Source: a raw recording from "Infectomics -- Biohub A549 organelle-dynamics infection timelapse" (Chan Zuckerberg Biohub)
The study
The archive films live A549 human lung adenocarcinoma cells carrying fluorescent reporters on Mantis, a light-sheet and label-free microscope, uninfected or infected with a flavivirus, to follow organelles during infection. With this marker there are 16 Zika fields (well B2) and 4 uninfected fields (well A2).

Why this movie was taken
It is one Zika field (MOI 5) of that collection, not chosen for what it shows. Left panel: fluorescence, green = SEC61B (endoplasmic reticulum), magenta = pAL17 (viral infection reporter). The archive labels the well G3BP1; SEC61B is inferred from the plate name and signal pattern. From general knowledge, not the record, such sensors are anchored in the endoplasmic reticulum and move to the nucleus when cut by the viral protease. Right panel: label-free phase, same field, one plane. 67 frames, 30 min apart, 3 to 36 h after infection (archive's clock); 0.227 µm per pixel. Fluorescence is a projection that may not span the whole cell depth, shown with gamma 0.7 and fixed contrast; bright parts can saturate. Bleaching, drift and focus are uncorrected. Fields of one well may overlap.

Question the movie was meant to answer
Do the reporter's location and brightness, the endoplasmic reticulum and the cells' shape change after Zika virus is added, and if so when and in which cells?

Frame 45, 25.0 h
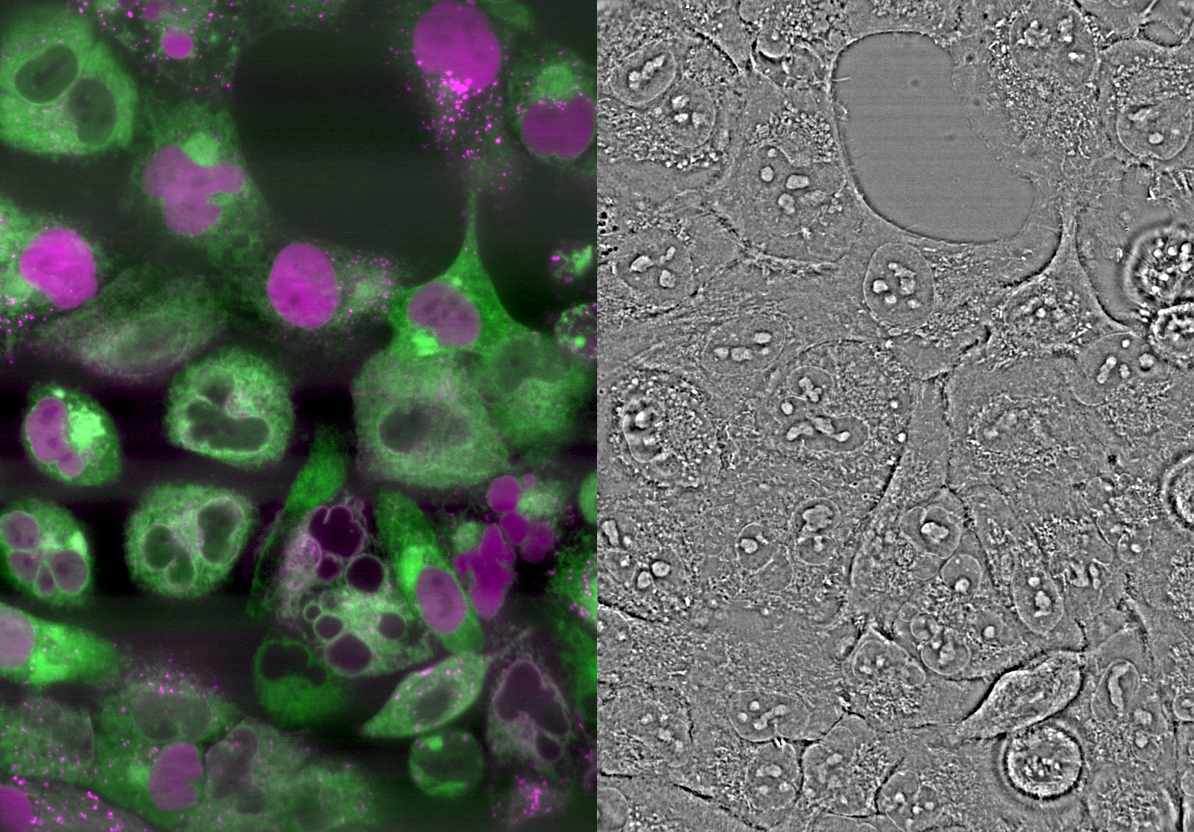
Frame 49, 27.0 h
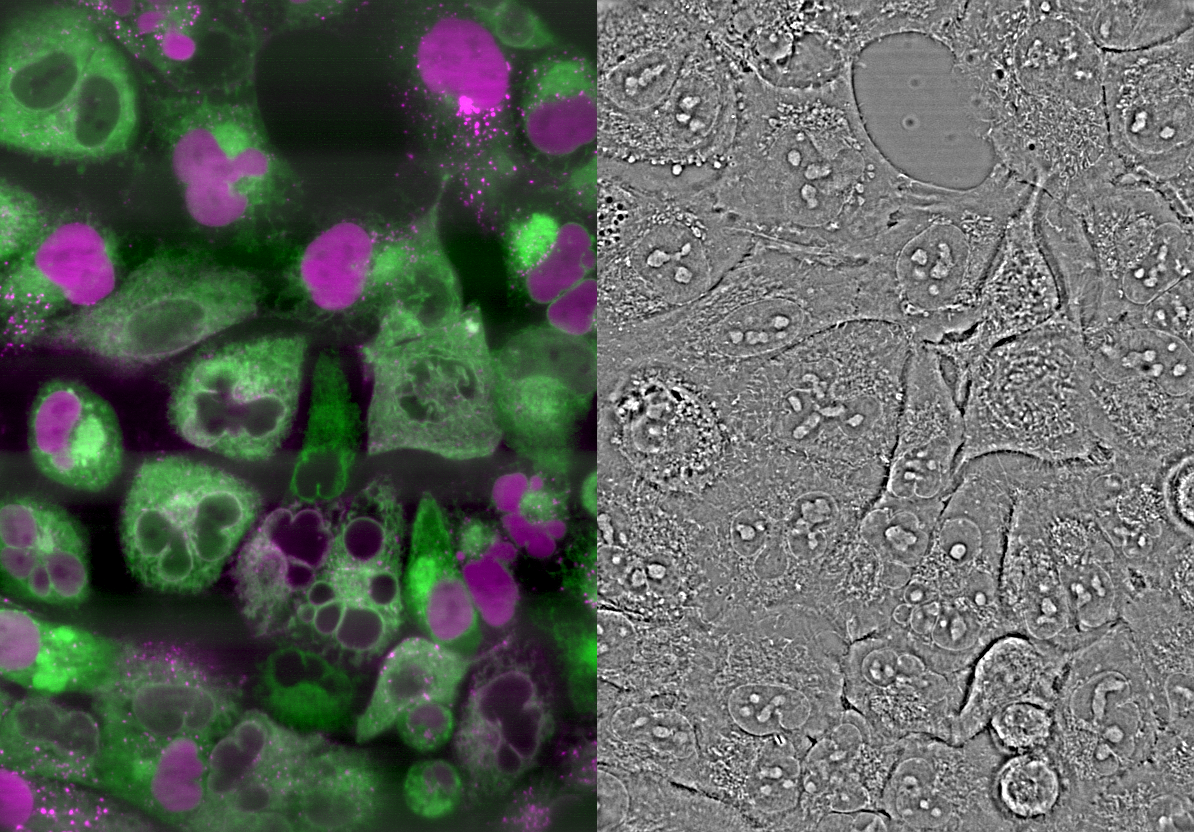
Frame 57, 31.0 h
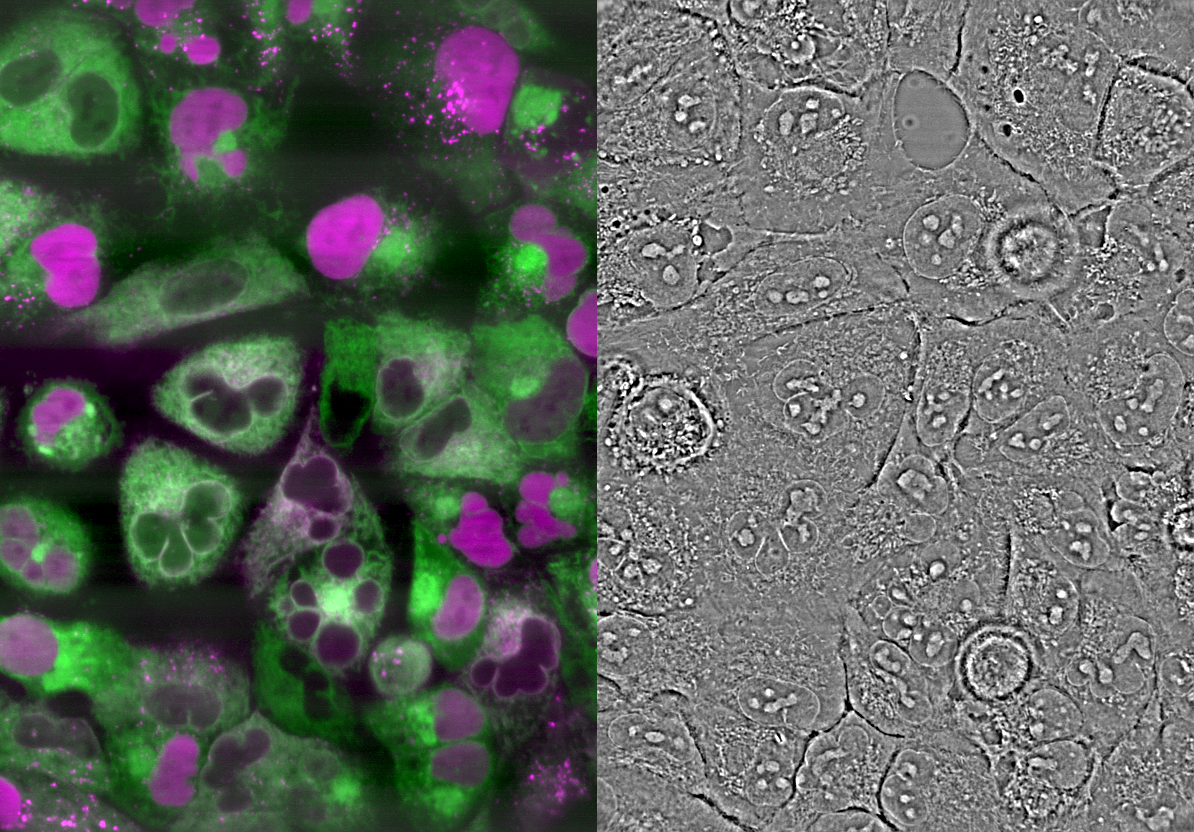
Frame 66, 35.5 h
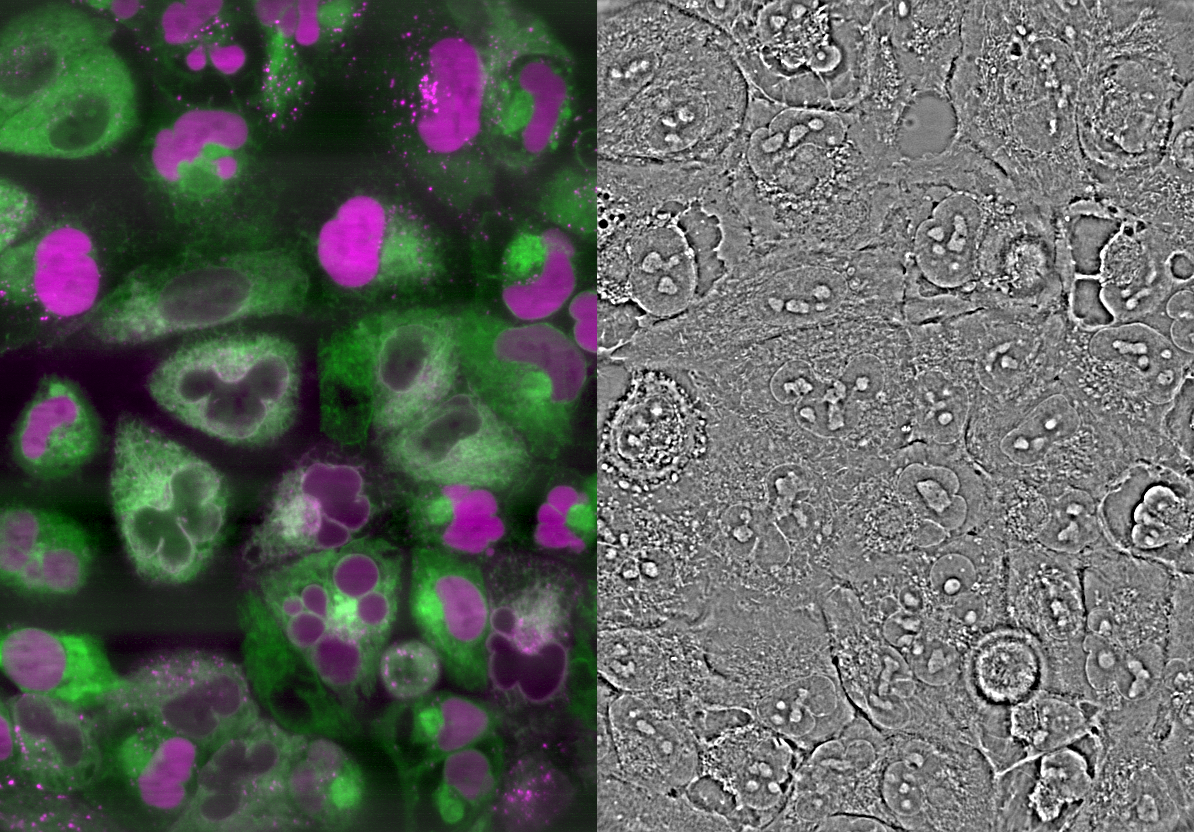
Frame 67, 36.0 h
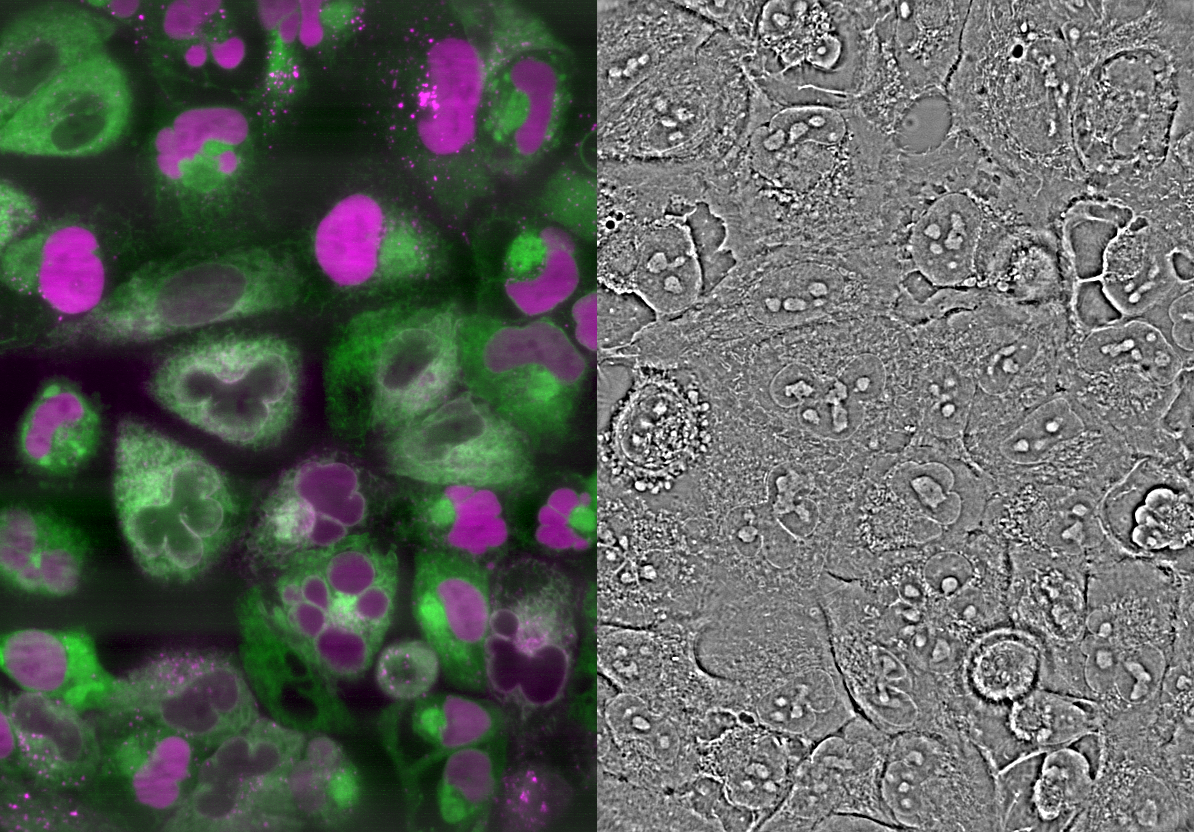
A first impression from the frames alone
A dense SEC61B condensate builds for hours, then loosens within about one frame interval. SEC61B concentrates between the nuclei from about 29.5 h, is very dense at 33 to 35 h, and is clearly looser at 35.5 h and smaller at 36 h, while the nuclear envelopes stay intact and the cell stays flat. Slow assembly and fast disassembly suggest a threshold event such as loss of microtubule anchoring, release of ER membrane crosslinks or failure of a replication compartment, rather than gradual turnover. Intact envelopes argue against mitotic entry. A focus change or a height change of the patch could contribute. Any link to viral replication is inference.

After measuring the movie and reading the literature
Virus-linked ER mass fell apart in three cells
In three Zika-exposed cells, from one well, a dense ball of endoplasmic reticulum beside the nuclei lost most of its bright area within about one to two hours while the cell stayed flat, and in one of them a smaller ball later came back; the cause is unknown.

What could not be tested comes first. These are projections of unknown depth taken every 30 min, with no microtubule, NS3 or double-stranded RNA marker. Mechanism, exact speed and the identity of the mass as a replication compartment are untested. All Zika fields are from one well.

Flaviviruses gather endoplasmic reticulum (ER) beside the nucleus, and live imaging has shown how the mass forms (PMC10754076). In the index cell, which has about six nuclei, the dense SEC61B patch reached 60 um2 at 35.0 h and fell to 23 um2 at 35.5 h and 13 um2 at 36.0 h. Patch signal rises slowly and falls fast, but thresholded area shows only a twofold asymmetry between the largest gain and the loss per interval. The cell total changed by 4% while the rest of the cell brightened by 13% and its sparse ER filled in, which suggests membrane moving outward. Clipping, an 8.5% rise in one neighbour and an earlier start of the outer rise weaken that. Nuclear rims, nucleoli and flat shape persisted.

Could the projection have produced it? A field-wide focus or light change is unlikely: the other patches kept 80% or more of their peak (6 in this field, 24 in others, only patches still detected), and sharpness was steady. A local change in patch height remains possible.

Two more cells did something similar. A multinucleated cell in this movie lost a 32 um2 patch between 24.5 and 26.5 h and regained 8 um2 by 30.5 h. A cell in field_B_2_003002 lost 39 um2 between 18.5 and 20.5 h, with no lasting return. Both stayed spread, but their total signal fell by about a quarter, the second cell's patch share recovered, and I ran no neighbour control for them. So loss of the patch is seen in three cells, outward movement in one.

It is uncommon: of 80 patch tracks screened, I inspected 16 and found 3 clear dispersals, 1 ambiguous and 12 that were not. Dense patches were in four of four Zika movies and neither of two uninfected ones, so uninfected cells cannot serve as a control for dispersal.

The patch itself is the known Zika ER mass; 'condensate' is not justified. The first reader's argument against mitosis holds. The threshold event is possible but untested, and microtubule release is weakly supported: nocodazole fragments viroplasms in one study but did not stop compartment motion or disperse established West Nile clusters.

Left as possibly new is spontaneous loss of the mature central mass. I did not find it in the passages read, which is a limited search. The deciding test is full-depth imaging every few minutes with a replication marker, in several wells.

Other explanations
1. Local height or focus change of the patch in the projection (about 25%). For: depth of projection unknown; lower nucleus hazy at frame 65; totals fell in two of three cells; no neighbour control for those two. Against, index: neighbours and sharpness stable, peripheral ER gained signal.
2. Loss of microtubule anchoring (a possible trigger within the best explanation, about 15% of it). For: nocodazole causes viroplasm fragments in SNB19 cells (PMC8699624). Against: Zika compartments grow, merge and move under nocodazole (PMC10754076); two hours of late nocodazole left West Nile clusters in place in A549 cells (PMC13288479).
3. Early cell death (about 7%). For: the ambiguous cell (87,452) breaks its patch into puncta in a granular cell; the index has one hour of follow-up. Against: the two other cells stay spread for hours.
4. Ordinary central ER, unrelated to virus (about 5%). For: no viral marker in the patch. Against: 0 strict patches in 2 controls (9 at the loose threshold).
5. Mitotic entry (about 3%). Against: intact envelopes and nucleoli, no rounding.

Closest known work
Nearest: PMC10754076 (opened, text passages; videos not seen). Live SIM of ER in Zika-infected HeLa cells; clusters grow, merge and converge into a perinuclear main compartment. Same: build-up of a central ER mass. Differs: small compartments disappear as the central one forms, division rarely recorded, and bortezomib gives more distributed compartments by hindering formation; passages read describe no spontaneous breakup of the mature mass. Left as new: three observed breakups of a central mass without a drug, one with partial return.
PMC8699624 (opened): compact toroidal or spherical Zika viroplasm at 24 h; nocodazole gives fragments, so breakup or failed assembly under drug is known.
PMC13288479 (opened): WNV and ZIKV vesicle clusters as aggresomes in A549 cells; late nocodazole does not disperse WNV clusters.
PMC9640912 (opened): live dengue protease reporter; perinuclear ER rises with nuclear reporter; no loss in passages read.
PMC13517270 (opened): NS3 alone builds a compartment-like structure; no disassembly in passages read.
PMC7708840 (abstract only): dense central ER matrix in Zika infection.
PMC8430881 (abstract only): loose, dynamic OSER structures, non-viral.

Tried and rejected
The automatic search listed 80 tracks; most top hits were tracking jumps or edge losses. A looser detector picked ordinary cytoplasm. Not counted after inspection: a rounding, dying cell (field_B_2_001001, 168,751), a dividing cell (main, 493,491), a cell that changed shape with blebs (field_B_2_002003, 61,311), gradual fading at the field edge (field_B_2_002003, 573,481, flagged at -74%), and the left-edge control drop. No rate per cell is given, since many tracks are broken and not all were inspected. I dropped the earlier statement that loss is orders faster than growth: it does not follow from the numbers. One Zika and two uninfected movies were not opened.

